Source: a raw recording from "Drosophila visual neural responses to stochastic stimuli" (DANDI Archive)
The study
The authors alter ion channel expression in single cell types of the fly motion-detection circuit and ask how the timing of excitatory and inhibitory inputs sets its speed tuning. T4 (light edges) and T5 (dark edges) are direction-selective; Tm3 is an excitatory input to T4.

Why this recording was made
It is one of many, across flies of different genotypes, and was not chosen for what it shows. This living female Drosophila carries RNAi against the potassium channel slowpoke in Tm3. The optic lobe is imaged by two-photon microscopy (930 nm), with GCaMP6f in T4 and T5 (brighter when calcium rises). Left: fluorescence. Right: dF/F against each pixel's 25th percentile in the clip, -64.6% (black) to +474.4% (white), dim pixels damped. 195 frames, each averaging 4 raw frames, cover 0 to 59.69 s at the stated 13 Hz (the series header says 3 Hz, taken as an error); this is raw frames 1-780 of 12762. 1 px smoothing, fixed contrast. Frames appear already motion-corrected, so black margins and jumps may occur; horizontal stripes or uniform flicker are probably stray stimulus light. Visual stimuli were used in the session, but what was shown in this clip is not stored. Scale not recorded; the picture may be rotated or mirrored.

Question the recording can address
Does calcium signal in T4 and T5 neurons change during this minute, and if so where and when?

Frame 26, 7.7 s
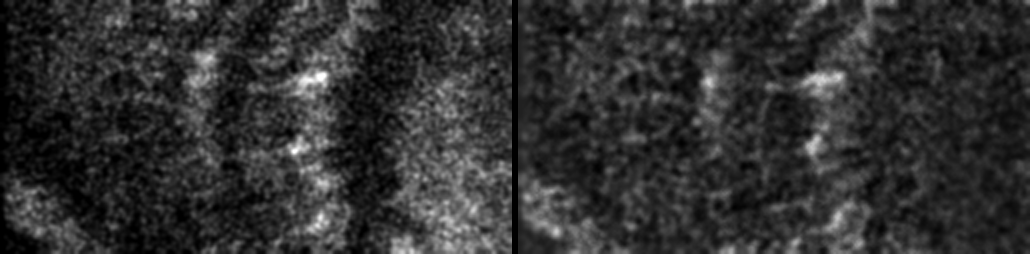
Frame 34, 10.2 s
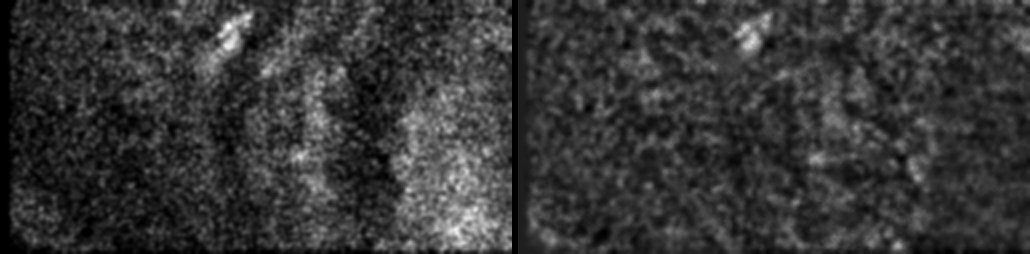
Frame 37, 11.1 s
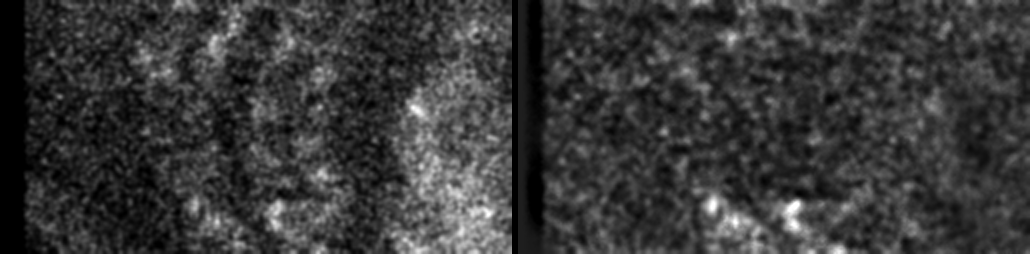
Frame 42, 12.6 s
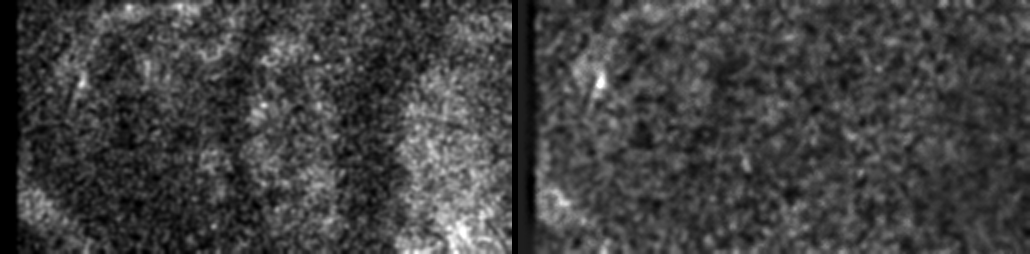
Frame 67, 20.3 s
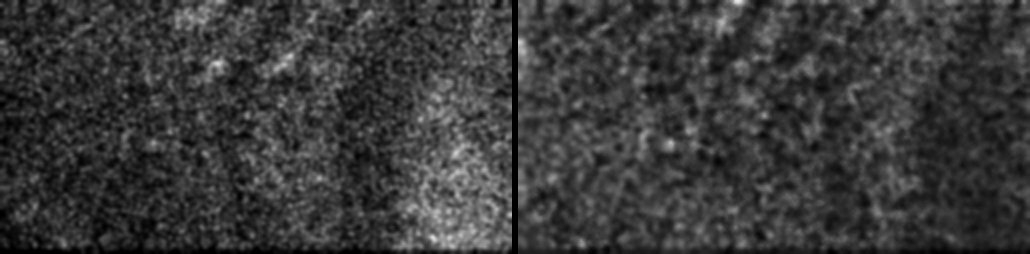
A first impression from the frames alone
Within one brightening, activity switches from one pair of layers to exactly the complementary pair, and does so again 48 s later. The frames show bands 2 and 4 active from 7.4 s and bands 1 and 3 from 11.1 s. The same order recurs at 55.4 and 59.1 s. In other work, layers 1/2 and layers 3/4 prefer opposite directions. If the bands are these layers, the switch is a reversal of both motion components, as with oblique motion followed by its opposite. A single edge sweeping once across the display would not predict this. Inference: the stimulus reverses or contains opposing edges, or imaged columns view different edges in turn. A network rebound after the first motion direction is less likely but not excluded.

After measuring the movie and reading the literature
Fly motion layers answer twice per brightening
Each time the display brightens, two of the four bands of motion-detecting nerve endings in this fly light up first, and a partly different set then lights up as a wave that runs one way and, on the next brightening, the opposite way, as expected from a bright edge sweeping in alternate directions.

What the clip cannot settle comes first: the stimulus is not stored, layers are not marked, the third rise ends after three frames of its late phase, and the source paper could not be opened.

T4 and T5 cells end in four layers of the lobula plate, adjacent layers preferring opposite directions (established; PMC7069908). Reading the four bands as layers 1-4 fits the anatomy but is inferred.

The reported order is there. As the scene brightens at 7.4 s, bands 4 and 2 rise first (+79, +18), then bands 3 and 1 at 11-13 s (+35, +17); this returns at 55.4 and 59 s. The second rise also starts with bands 2 and 4 (+44, +45) and continues with band 3 (+72), but without band 1. So bands 2+4 lead in 3 of 3 rises, and the 1+3 sequel occurs in 2 of 3. The switch is not exactly complementary: band 4 is still active in the late phase.

The late phase is a wave along the bands, in opposite directions in rises 1 and 2. Block peak times are mirrored (rho -0.93, n=36), as in 5 of 6 movies, most cleanly in a control fly (360 blocks, slope -0.98, sum 47.1 s, SD 0.11). Rises 1 and 3 keep the same order in the 3 of 3 movies where this could be measured. A bright edge sweeping alternately in two directions predicts this. Two results do not fit: in the main movie, rise 2 against rise 3 gives rho +0.21 on a truncated window, and the two dark sweeps are reversed in only some movies (rho -0.72 to +0.49). I therefore claim alternation for light rises only.

The early phase is what one edge does not explain. It starts with the first stray light in both sweep directions and is missing when dark sweeps begin (z 0.1, 0.3). As the last light leaves, bands 1 and 3 are active instead. In the three movies with an early phase, early and tail pixels are separate sets (0/38, 0/38, 1/38). A glow that spreads and shrinks around the edge would do this (about 45%, inferred), but so might separate T4 and T5 endings, or a stimulus with two motions (about 25%).

Averaging four frames or the small registration shifts cannot create opposite travel or layer order. The two-phase order occurs in a control and an overexpression fly, so it is no mark of slowpoke loss. What is left beyond known layer maps is one unexplained early response, layer-resolved in one fly. The stimulus file would settle it.

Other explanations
1. Two programmed motions in each brightening (opposing or oblique edges, then the reverse), the first reader's main idea: about 25% for the early phase. For: the same rows respond in 2/4, then 1/3. Against: smooth stray-light rise; early phase unclear in 2 of 5 readable flies.
2. Different columns in each band view the edge at different times: about 12%. Against: same rows active in both phases; neurites between bands run nearly perpendicular to them (frames 188-191). Column tilt is unknown.
3. Non-directional light-onset response biased to layers 2/4: about 13%. For: T4/T5 flash responses exist (PMC13211874); ON only. Against: does not predict a layer pair, or the 1+3 tail at light loss.
4. Network rebound: about 2%. Against: the late phase follows row position in opposite order in alternate rises, not a fixed delay; it also occurs in two flies with no clear early phase.
5. Brain movement or focus: about 3%. For: shifts coincide with rises. Against: layer-specific and repeated in a control fly.
6. slowpoke RNAi in Tm3: under 5%. The two-phase order is in one control and one overexpression fly, and unclear in the one other readable RNAi fly.

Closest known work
Nearest opened: PMC7069908, review: each lobula plate layer receives T4/T5 tuned to one cardinal direction, adjacent layers opposite; T4 answers ON, T5 OFF edges. Same: layer-specific responses to edges. Left as new: only the early 2+4 response before the edge wave and the 1+3 tail at light loss, seen by layer in one fly and without a known stimulus.
PMC5047565 (opened): diagonal gratings activate two cardinal regions. Same: two regions co-active. Differs: no switch in time.
PMC8769539 (opened): ON/OFF edges at 20 deg/s, gradual tuning maps. Differs: no such sequence in passages read.
PMC13211874 (opened): T4/T5 flash responses; recordings begin with ON/OFF edges in four directions. Differs: no early-then-opponent order in passages read.
PMC8371135 (opened): ON inputs to T5; not close.
Maisak et al. 2013: known only through PMC7069908.

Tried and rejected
First registration of the other movies gave no picture; redone in a check. NMF was only a guide. One test crashed on tied times and was rerun. Dark sweeps as mirror images: not supported, 2 of 5 movies positive, so dropped. Band 2 as the opponent of band 1 in rise 2: suggestive, not significant (0.096). Early-phase times between rises: main rise 1 against rise 2 rho 0.9 on only 7 blocks, rise 1 against rise 3 0.56; rec_15983150 0.14 and 0.61, so no claim is made about early travel. Early maps repeat across rises with r 0.29, 0.83, 0.44 in the main movie, so the rise-2 pattern differs in detail. In control rec_15982667, blocks picked at 55.4-57.6 s show a spike near 57.3 s, unexplained. rec_15982750 was not usable. Early-set scores inside the selection windows are circular; only cross-window values are used.

